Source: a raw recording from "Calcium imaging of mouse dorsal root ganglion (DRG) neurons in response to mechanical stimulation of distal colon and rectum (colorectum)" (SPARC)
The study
The authors remove mouse colorectum with its spinal nerves and T12 to S1 DRGs still attached, keep them in 32–34°C Krebs solution, and image neuronal responses to mechanical stimulation (distension, mucosal shear) and then to chemicals applied to the colorectum. They ask which neurons respond and where they lie.

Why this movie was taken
It is one of many recordings, one ganglion and stimulus each, collected to survey responses across spinal levels. This is the T13 ganglion of a male mouse, 22.8 weeks, zymosan group (the record does not describe that treatment). Judging by the file name, the stimulus is fluid flow along the colorectal lining; onset times are not recorded. VGLUT2 sensory neurons express GCaMP6f (brighter when calcium rises); widefield. Top panel: fluorescence as deposited, reduced in size. Bottom panel: the same field, aligned, showing each spot's rise over baseline relative to its surroundings (black none, white 4%), lightly smoothed. It hides field-wide changes; movement, focus shifts or debris can light it up, and rings or crescents are probably dust. 175 frames, 0 to 33.9 s, one kept in 16, so brief events can be missed. Scale not recorded. Only a small share of a ganglion's neurons serve the colon; the recording may be uneventful.

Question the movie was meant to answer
Do any neurons in this ganglion change calcium during mucosal shear, and if so which, where and when?

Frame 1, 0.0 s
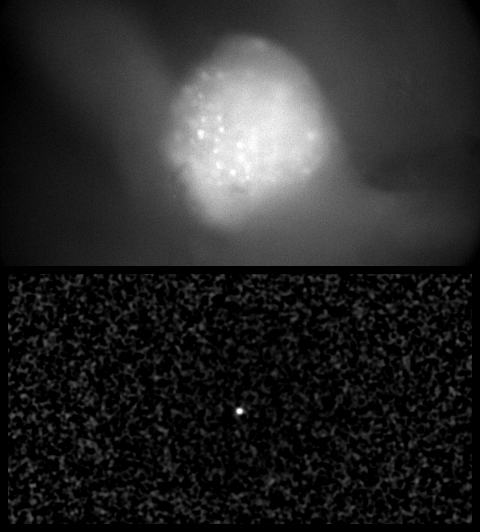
This T13 dorsal root ganglion holds the cell bodies of sensory neurons, each sending one axon branch to the periphery and another to the spinal cord. Here a small share should reach the colorectum through the attached nerves. Fluid shear along the mucosa would have to open mechanically gated channels in those distant endings, either directly or through signals from the epithelium. Spikes would then travel to the ganglion, and where they invade the soma, voltage-gated channels admit calcium that GCaMP6f reports. A somatic flash is thus a delayed, smoothed readout of firing that began in the gut wall.

Most of the ganglion is at rest: a few dozen somata, mainly along one flank, stand out from the diffuse glow, but their brightness alone may reflect indicator level, depth or steady calcium rather than firing. One neuron near the middle of the ganglion is different. Its compact, soma-sized spot is well above its own baseline and coincides with a bright cell in the raw image, so its calcium is probably already raised. Because this is the first frame and stimulus onset is unknown, the activity could be spontaneous, left over from earlier handling, or an early shear response; its later time course should help separate these.

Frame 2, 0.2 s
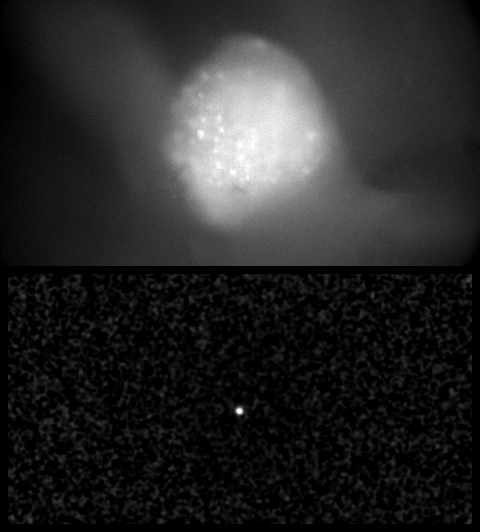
The same mid-ganglion neuron still holds its calcium above baseline, and no other soma has joined it. Its signal stays compact and centred on the same cell body, with no new soma-sized rise among the brighter neurons along the flank. The change elsewhere is only a drop in background noise.

Persistence over 0.2 s does not require continued firing. A burst before the recording could still be visible, because GCaMP6f signals in sensory somata commonly outlast the spikes by hundreds of milliseconds or more, while calcium is buffered, pumped out and taken into stores. Ongoing spikes could equally be sustaining it. The display saturates at 4%, so a modest rise or fall could be hidden. Activity confined to one cell fits independent firing of a single afferent better than a ganglion-wide disturbance, but does not show that this neuron serves the colon or is responding to shear.

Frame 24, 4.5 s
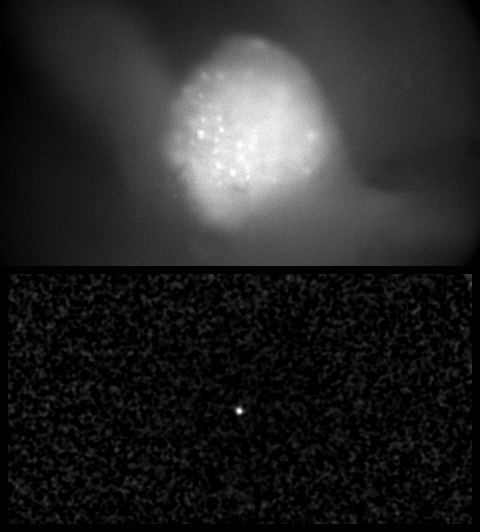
The mid-ganglion neuron keeps its calcium raised for more than four seconds, and it is still the only soma doing so. Its signal stays on the same cell body in every sampled frame. By 4.5 s it looks slightly smaller and less intense, which suggests a slow decline that saturation at 4% may have partly hidden.

This duration makes one or a few spikes just before the recording an unlikely source, since GCaMP6f would normally have fallen further by now. The neuron either keeps firing at a low rate, so that each spike tops up its calcium, or is slowly clearing a large earlier load. In other sensory neurons, mitochondria take up such a load and release it gradually, prolonging recovery. A gradual fall fits clearance or slowing discharge.

No fresh rise appears here or along the flank, so nothing marks a shear onset, and activity that began before the recording remains the simplest reading.

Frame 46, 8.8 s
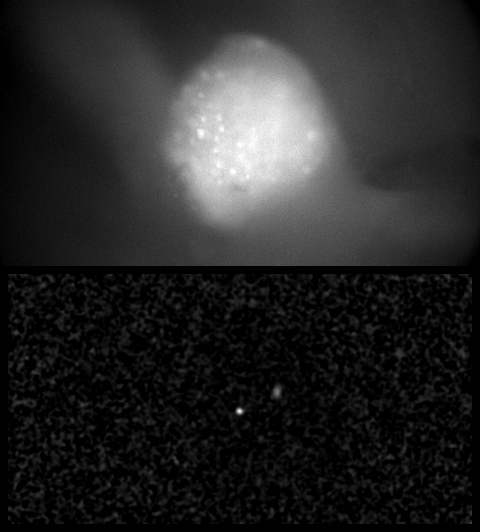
A second neuron has probably begun to load calcium, while the first leaves its near-plateau and starts to clear in earnest. The new rise lies a few soma widths from the first, toward the ganglion's brighter interior. It is absent at 7.4 s, faint at 8.0 s and clear at 8.8 s. GCaMP6f follows a single spike within about 200 ms, and in colorectal DRG somata spikes faster than 0.5 Hz begin to summate [PMC6513768], so a build-up this gradual fits repeated spikes.

The ganglion itself is tugged abruptly at about 7.2 s, by roughly a twentieth of a soma width, most along the flank and least at the opposite edge. The pull could come from fluid entering the colon, from colonic movement or from handling; it is not a recorded flow onset. The new signal follows within a second, which makes it a candidate for a mechanically driven response but also demands caution, because it is blurred and no distinct soma lies there. A sideways shift this small would hardly change the light at that spot, though a slight local focus change is harder to exclude.

The first neuron holds nearly steady until about 7 s, then drops by about a quarter by 8.8 s, as if its firing has slowed. A residual load that large could hide small additions, so the opposite trends do not show whether the two cells share any drive.

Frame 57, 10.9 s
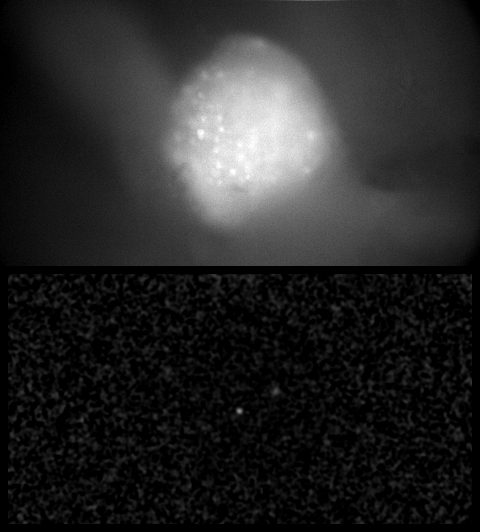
The second neuron, if it is one, peaks and then begins to clear its calcium. Its signal keeps building until about 9.5 s, roughly 2% above baseline, and has fallen to about half by 10.9 s. This course fits a spike train of a second or two that ended or slowed, letting pumps, exchangers and internal stores outpace calcium entry. If shear drove it, the ending would have adapted or the flow would have eased; neither can be tested here, and spontaneous firing fits as well.

The tissue pulled aside at 7.2 s is drifting back over these same seconds, so a change in focus remains a rival explanation. Against it, the sharp flank somata moved most and stay quiet, and the signal keeps its place.

The first neuron also dims steadily, to less than half its earlier signal, continuing its recovery. No further neuron joins, so there is no sign of a population response.

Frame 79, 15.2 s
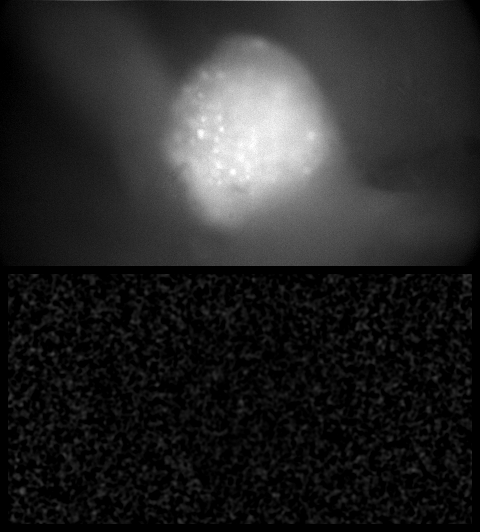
Both neurons have now cleared nearly all the calcium the reporter can resolve, and by the end the ganglion is close to silent. The second, provisional neuron fades with a slow tail and is lost in the noise by about 13.5 s. The mid-ganglion neuron falls until 12.5 s, hesitates at a low level to about 14.0 s, then drops out by 14.6 s. Its cell body also stands out less from the surrounding glow in the raw image, so much of its earlier brightness was raised calcium rather than simply high indicator level. Bleaching is an unlikely cause, since the equally exposed flank somata keep their contrast.

The pause before the final drop suggests that a little calcium entry continued and then stopped, probably sparse spikes on a slowing discharge. Pumps, exchangers and slow release from mitochondria also shape such a recovery, and the movie cannot separate them.

With most of the load gone, a new burst in this neuron should be easier to see. By 15.2 s there is only a trace within noise, so if shear is already flowing, it is not sustaining a clear response here.

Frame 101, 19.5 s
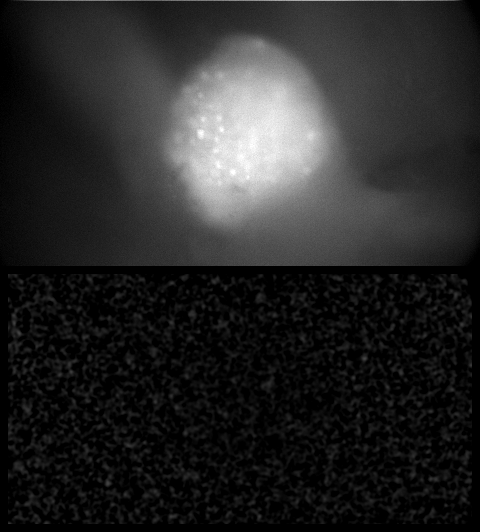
A third neuron, probably, loads calcium beside the second one's site and then clears most of it. Its slightly blurred signal is absent at 15.0 s, visible by 15.4 s, strongest at about 17.1 s and only a trace by 19.5 s. It is centred a little more than one soma width from the earlier event, and both signals stayed put while they lasted, so this is more likely a neighbouring cell than the same one firing again. The ganglion is almost motionless here, which favours calcium over tissue movement. A rise lasting more than a second fits a short train of spikes rather than one.

The mid-ganglion neuron also reloads a little, peaking at about 16.0 s and again near 18.3 s. These blips are small but exceed noise, sit exactly on its soma and appear in the raw image too. They suggest that it resumed sparse firing, which makes slowing discharge a likely part of its long recovery.

The first blip overlaps the new neuron's rise. Shared input from flow or a colonic contraction could do this, as could independent spontaneous firing. No population response develops.

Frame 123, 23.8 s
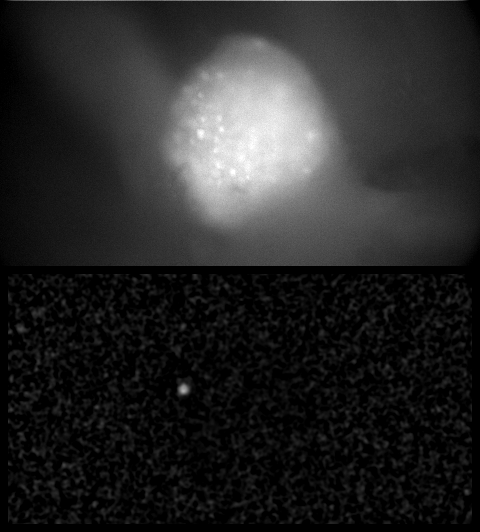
A neuron in the flank population, near the ganglion's edge and well away from the earlier sites, has begun loading calcium in two steps. A faint, soma-sized rise starts at about 20 s, peaks at 21.0 s and sinks back by 21.8 s. A second, larger rise follows from about 22 s and is near its strongest at 23.8 s. The first step is small but exceeds noise and sits on the same soma, so it probably reflects a few early spikes. The second grows over nearly two seconds, as accelerating or continuing spikes would do when calcium entry outruns removal.

Its soma is inconspicuous in the raw image, as a cell with low resting calcium could be. The sharper somata beside it stay dark and the ganglion is not moving, so tissue movement is an unlikely cause. A marginal trace appears in the brighter interior at about 21.2 s, too weak to count alone.

The mid-ganglion neuron shows no further clear rise, and the interior cell active at 17 s has finished clearing. Starting from quiet, the flank rise is the best-formed candidate for a shear response so far. With no known flow onset, spontaneous firing remains possible.

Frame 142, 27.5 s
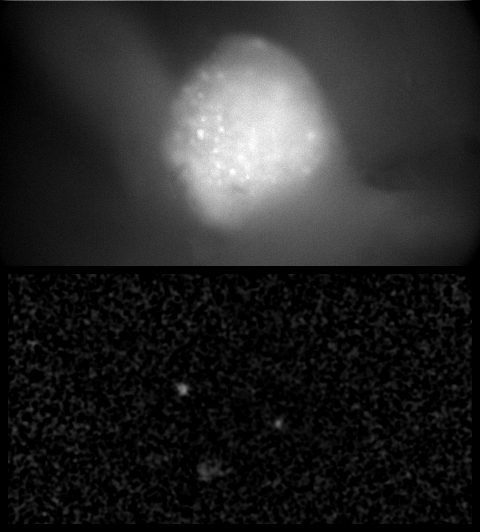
The flank neuron keeps firing while activity may be starting at two other sites. Its calcium peaks at 24.0 s, falls by nearly a third by 25.3 s, then partly recovers and holds between about 26.1 and 27.1 s before easing again. A partial recovery on the same soma needs renewed calcium entry, so further spikes probably arrived; clearance of one earlier load would only decline.

A broad, dim signal near the ganglion's tapered end appears from about 25.7 s. A small, compact one in the ganglion's brighter interior follows from about 26.1 s, and both strengthen to 27.5 s. The interior signal is probably a neuron. It lies several soma widths from the earlier interior sites, so it is a different cell. Its slow climb suggests repeated spikes. The broad signal spans about two soma widths, as light from an out-of-focus neuron or small cluster would.

The ganglion is still at this moment and the sharp flank somata stay quiet, which argues against tissue movement for either signal, though debris over the broad one is harder to exclude. Onsets within half a second could reflect a shared stimulus such as shear, but one pair could coincide by chance.

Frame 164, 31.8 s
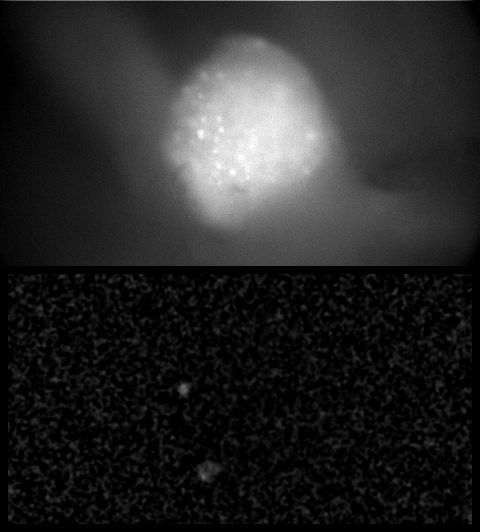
The flank neuron takes on a sudden fresh load of calcium and then clears much of it, while the interior neuron reaches its peak and recovers. The flank signal dips to 27.9 s, jumps by about 3% of baseline fluorescence between 27.9 and 28.4 s, then sinks to a low at about 30.2 s. In colorectal DRG somata one spike usually lifts GCaMP6f by more than 3%, with recovery in 1 to 2 s [PMC6513768]. This step therefore looks like one or a few spikes added to a calcium level that was already raised. Its signal is still well above baseline at 31.8 s.

The interior neuron climbs until about 28.8 s, falls to half by 30.4 s and is a faint trace at 31.8 s. A rise of more than two seconds fits a train of spikes rather than one. Its peak follows the flank neuron's jump closely, which a common input such as shear could explain, but one overlap may be chance.

The broad signal near the tapered end keeps building to about 31 s without following either cell and without changing place. It brightens without a paired dark edge, so an out-of-focus neuron or small cluster holding calcium fits better than tissue movement; debris remains possible. No wider recruitment appears, so any shear response here is sparse.

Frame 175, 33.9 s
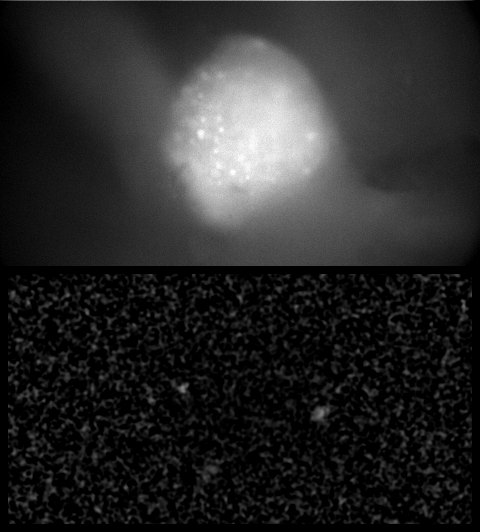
Another neuron is probably loading calcium as the recording ends, on the ganglion's edge opposite the flank population. Its signal is no more than a trace at 31.8 s, steepens from 32.1 s, is clear by 32.5 s and still strong at 33.9 s. A steep rise followed by more than a second of elevation suggests a spike train rather than one spike. An isolated bright soma lies nearby but not beneath it, and the light has a wide halo, as from a cell below the focal plane. The ganglion is not moving at this time, which makes edge movement unlikely.

The flank neuron brightens again from 32.1 to about 33.0 s and eases by 33.7 s, supporting intermittent firing. The interior neuron also reloads slightly, peaking near 33.3 s just above noise. Rises in three cells within about a second could reflect shared drive, but this is a single grouping and the interior one is weak.

The broad signal near the tapered end persists in place. It looks ring-like in some frames, which a dust ring would do, but it arose without tissue movement, so a large or out-of-focus neuron remains at least as likely.

Overall, a few scattered cells changed calcium at different times. This fits sparse shear responses or spontaneous firing, and without a flow onset the movie alone cannot identify a shear-sensitive colorectal neuron.

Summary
Sensory neurons in this T13 ganglion would signal colonic shear by firing at mucosal endings; spikes reaching the soma admit calcium, which GCaMP6f reports. Most visible neurons stayed quiet. A mid-ganglion neuron began with raised calcium, held it until about 7 s, cleared it by 14.6 s and showed small rebounds near 16.0 and 18.3 s. The ganglion was tugged slightly at 7.2 s. Two blurred, probably deeper neurons, just over a soma width apart, then had one transient each, at about 8–13 s and 15.4–19.5 s. A flank neuron made a small rise at 20–21.8 s, loaded strongly to 24.0 s, jumped again at 28.4 s and brightened at 32.1–33.0 s, so it probably fired repeatedly. An interior cell, several soma widths from the other interior sites, rose from about 26.1 s, peaked at 28.8 s and reloaded slightly near 33.3 s. Another probable neuron, on the opposite edge, rose from 32.1 s and stayed active to the end. A broad signal near the tapered end, from 25.7 s, may be a large or out-of-focus neuron; debris is not excluded. No population response developed.

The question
The movie answers partly. It shows which cells change calcium, where and when, but not whether shear caused it. The mid-ganglion neuron (0.0 and 8.8 s, lost by 14.6 s) and the flank neuron (27.5 and 33.9 s) are the firmest. The mid-ganglion neuron was already active at the start, so mainly its recovery is seen. The flank neuron, rising from quiet, is the best shear candidate. In another shear recording of this ganglion at a different focal layer, a soma elsewhere in the ganglion also starts at about 20 s, peaks at 21 s, dips and peaks again at 24 s. Matching timing in two runs hints at a stimulus with a fixed schedule, although the match was noticed afterwards, involves one cell in each and lacks a recorded flow onset. The signals at 8.8 s, 17 s, 27.5 s (interior) and 33.9 s (opposite edge) lack a clear soma and are provisional. Spontaneous firing could explain them. Nothing identifies any cell as colonic.

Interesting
1. The mid-ganglion neuron stayed high for about 7 s and then took about as long to fade. Isolated GCaMP6f transients in colorectal DRG somata recover in 1–2 s [PMC6513768], so continued, slowing discharge is likely, and its later rebounds support that. Mitochondrial buffering could add to it. I am confident of the slow course, less of its cause. Recording spikes during imaging, then blocking mitochondrial uptake, would separate them.

2. The sharp, bright flank somata stayed quiet while mostly inconspicuous cells became active. Bright cells may simply be shallow or express more indicator, may have high resting calcium, or may serve other targets. The pattern is fairly clear, its meaning is not. Nerve stimulation would test responsiveness, and colonic retrograde tracing would test target.

3. The flank neuron's later rises nearly coincided with activity elsewhere: the interior cell's peak (28.4–28.8 s), and the opposite-edge onset and interior reload (32.1–33.3 s). Shared input, coupling through satellite glia (glial gap-junction coupling increases in mouse DRG after colonic inflammation [PMC4602093]) or chance could explain this. Confidence is low. Longer recordings with time-stamped flow, without flow, with the colonic nerves blocked, and with gap junctions blocked would distinguish these.

